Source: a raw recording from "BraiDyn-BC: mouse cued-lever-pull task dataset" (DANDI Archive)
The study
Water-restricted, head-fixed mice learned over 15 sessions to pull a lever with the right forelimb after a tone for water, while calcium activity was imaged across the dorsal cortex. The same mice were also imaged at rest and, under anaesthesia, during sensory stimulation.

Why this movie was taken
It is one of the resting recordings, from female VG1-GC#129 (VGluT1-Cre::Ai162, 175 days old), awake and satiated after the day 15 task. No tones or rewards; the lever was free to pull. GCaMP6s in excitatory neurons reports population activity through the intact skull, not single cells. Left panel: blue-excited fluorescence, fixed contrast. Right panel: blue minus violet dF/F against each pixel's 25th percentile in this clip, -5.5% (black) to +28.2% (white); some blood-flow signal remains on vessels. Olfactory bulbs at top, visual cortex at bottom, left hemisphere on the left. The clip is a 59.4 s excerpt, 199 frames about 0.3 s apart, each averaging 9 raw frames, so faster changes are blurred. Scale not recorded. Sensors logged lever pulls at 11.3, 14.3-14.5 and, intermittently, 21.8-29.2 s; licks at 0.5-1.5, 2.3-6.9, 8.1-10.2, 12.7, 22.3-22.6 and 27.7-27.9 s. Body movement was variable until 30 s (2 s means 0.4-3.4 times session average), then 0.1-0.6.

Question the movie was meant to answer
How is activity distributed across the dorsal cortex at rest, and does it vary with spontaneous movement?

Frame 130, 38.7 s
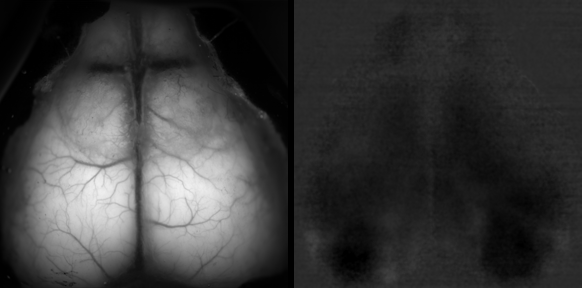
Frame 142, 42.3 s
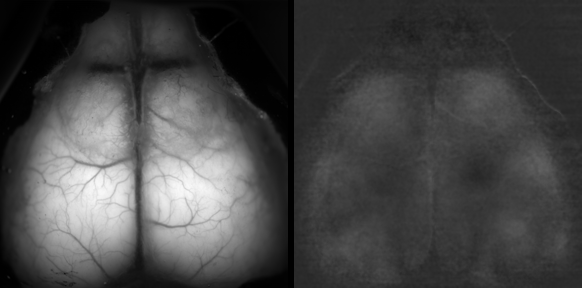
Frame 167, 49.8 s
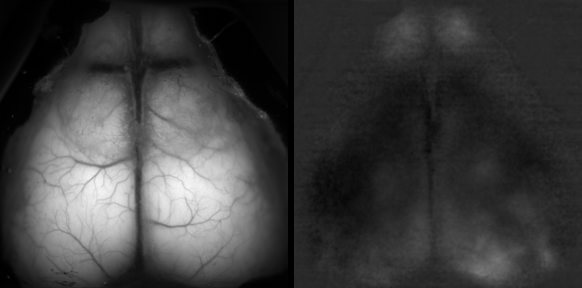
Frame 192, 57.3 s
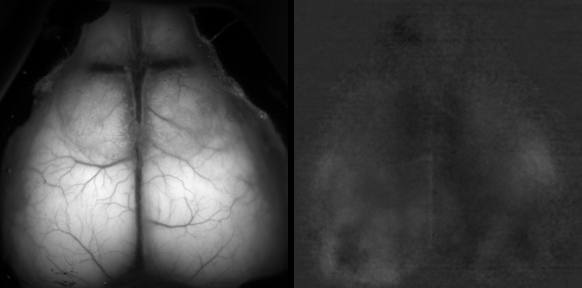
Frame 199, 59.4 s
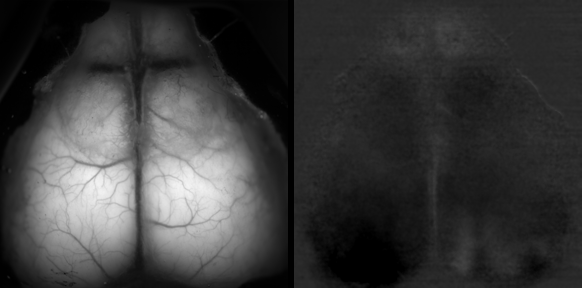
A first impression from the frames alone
Left visual cortex shuts down almost alone after a left-biased volley. Seen: the 58.5 s volley is stronger on the left. By 59.4 s the left is far below baseline over a broad area, while the right keeps medial activity and only a small lateral trough. A left-sided trough also occurs at 6.6 s, and at 19.2 s the right sinks instead. Established: shared arousal and callosal input favour matched hemispheres. Inference: activity-dependent local inhibition after a volley, or one-eyed visual or eyelid input. Either would show that the visual off-state can be entered by one hemisphere.

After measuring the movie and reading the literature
Visual cortex sometimes quiets on one side
In a resting mouse the left visual cortex fell well below its usual activity while the right stayed close to its own, but similar one-sided dips occur on either side in four of five other recordings, no more often than chance fluctuation predicts, and only 4 of 30 left-heavy bursts were followed by one.

Two tests the strong claim needs could not be run: eye video, and frames after the clip ends. The two that could be run went against it. Across six movies volley asymmetry does not predict trough asymmetry, and one-sided troughs are not in excess of chance fluctuation.

The first reader saw a burst in visual cortex at 58.5 s, stronger on the left, then a deep left-sided quiet state. The pixels agree. Left and right visual boxes read 9.5 and 4.9% at frame 196, then -5.0 and -0.3% at frame 199. The left value is clipped by the display; unclipped blue gives -6.7 and +0.3%. Relative to its own median the right is slightly low too (blue -1.6, corrected -2.8). The left dip is as deep as the clip's two-sided dips, while frontal, trunk and barrel cortex match across the midline. Blood flow does not account for it.

It is not peculiar to this moment. By one blue threshold, one-sided dips occur in four of five other recordings, on either side, 25 episodes in all six movies. Random-phase surrogates that keep each side's rhythm and their coupling give 28.1 (95% 20-37). Frame 199 is unusual in blue, where 1.9% of surrogate clips match its depth and lopsidedness, but not in the corrected signal, where 57% do.

A bigger volley does not reliably dig a deeper trough. Of 30 left-stronger volleys, 4 were followed by a lopsided left trough and 1 by a lopsided right one; none followed 7 right-stronger volleys; 19 of 24 lopsided troughs had no sharp volley just before. A raw correlation looked convincing (r = -0.46) but shares the pre-volley level with both variables; with that included it is nil (p = 0.61 and 0.93). The sample is small, so a weak dependence could hide.

The best reading is ordinary one-sided fluctuation on shared activity. The nearest opened paper already reports that monocular V1 is less bilateral in awake mice (PMC6510533). A saccade remains a plausible trigger for this instance, since mouse V1 responds to saccade direction without retinal input (PMC9534749). The authors filmed only the right eye. A delayed right-sided dip cannot be ruled out.

In the passages searched, the source paper does not describe such asymmetry. The observation stands; activity-dependent, one-hemisphere shutdown does not.

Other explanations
1. Activity-dependent inhibition after the volley (about 7% as a general rule). Test needed: trough asymmetry against volley asymmetry. Run, and it came out against. With the pre-volley difference as covariate and permutation within movie, coefficient -0.07 (p=0.61; blue, n=36) and -0.01 (p=0.93; corrected, n=32) without this event; p=0.46-0.85 with it. For: same-side lopsided troughs follow 4 of 30 left-stronger volleys against 1 of 30 on the opposite side, and the raw correlation of jump with trough asymmetry is r=-0.46, p=0.005, though it shares the pre-volley level. Per-hemisphere volley amplitude against trough level correlates positively, opposite to the idea (corrected r=0.38 left, 0.39 right, n=99; blue 0.13 and 0.30, n=114), though slow drift shared by both could cause this. In the same clip the 57.0 s volley (blue left 11.1, right 6.0) gave minima -3.9/-1.4, and the 50.4 s volley (10.1/5.5) gave -5.1/-4.2. A weak effect is not excluded.
2. Saccade, blink or one-eye input (about 15% for this event). Test needed: eye video, not available here; only the right eye was filmed. For: mouse V1 responds to saccade direction even without retinal input, with suppression for the non-preferred direction (PMC9534749). Against: darkness and light shielding limit visual input, not saccade signals. Volleys were stronger on the left in 30 of 37 cases, which could equally be optics or ROI placement.
3. The right follows with a delay (about 15%). Test needed: frames after 199, not available. For: at 30-32 s both were low and the left recovered first. Against: best overall lag is zero frames.
4. Blood-flow, display or motion artefact (below 5%). Dip larger in blue alone, small violet difference, area-restricted. The violet trace was only inferred, not seen.
5. Epileptiform GCaMP-line event then suppression (below 5%). Authors report none in these animals; width cannot be judged at 0.3 s.
Rivals 2 and 3 can overlap with the best explanation.

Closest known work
Nearest, PMC6510533 (passages opened): wide-field voltage and calcium imaging in awake mice. Same: ongoing activity is largely bilateral, and monocular V1 is less bilateral in both task and passive conditions; it plots unilateral (left-right) power. Differs: correlations and spectra, not single below-baseline troughs, and no volley-to-trough test. Left as new: only the single-event description and a null test of the volley rule in six clips.
PMC9534749 (passages opened): direction-selective saccade responses in mouse V1, persisting after retinal block, with non-preferred suppression. Same: a possible route to one-sided change. Differs: single units, no two-hemisphere imaging.
PMC5604087 (search result only): interictal-like events in GCaMP6 lines. Rival for sharp volleys only.
PMC4686423 (search result only): optogenetically induced, spatially restricted slow waves. Different method and claim.

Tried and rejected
- Clipping as the cause: rejected, the unclipped blue panel shows a larger dip.
- Blood flow: rejected as sole cause.
- Whole-hemisphere illumination or tilt: rejected, non-visual areas match.
- Nine-frame averaging: can hide lags below 0.3 s and blunt peaks; cannot make a two-frame one-sided dip. Per-pixel 25th-percentile baseline: sets the zero of each side, so comparisons were repeated relative to each side's median. Excerpting: does matter, as it cuts the event off.
- Fixed left-leads-right lag: none, best lag zero.
- Volley asymmetry predicts trough asymmetry: raw form looked positive, vanished with covariate and permutation, absent with another peak definition (corrected r=0.15, blue r=-0.06). Two single-movie results differ in sign: other2 r=+0.65, p=0.003 corrected; main r=-0.44, p=0.08 blue.
- One-sided troughs as an excess over chance: rejected by surrogates.

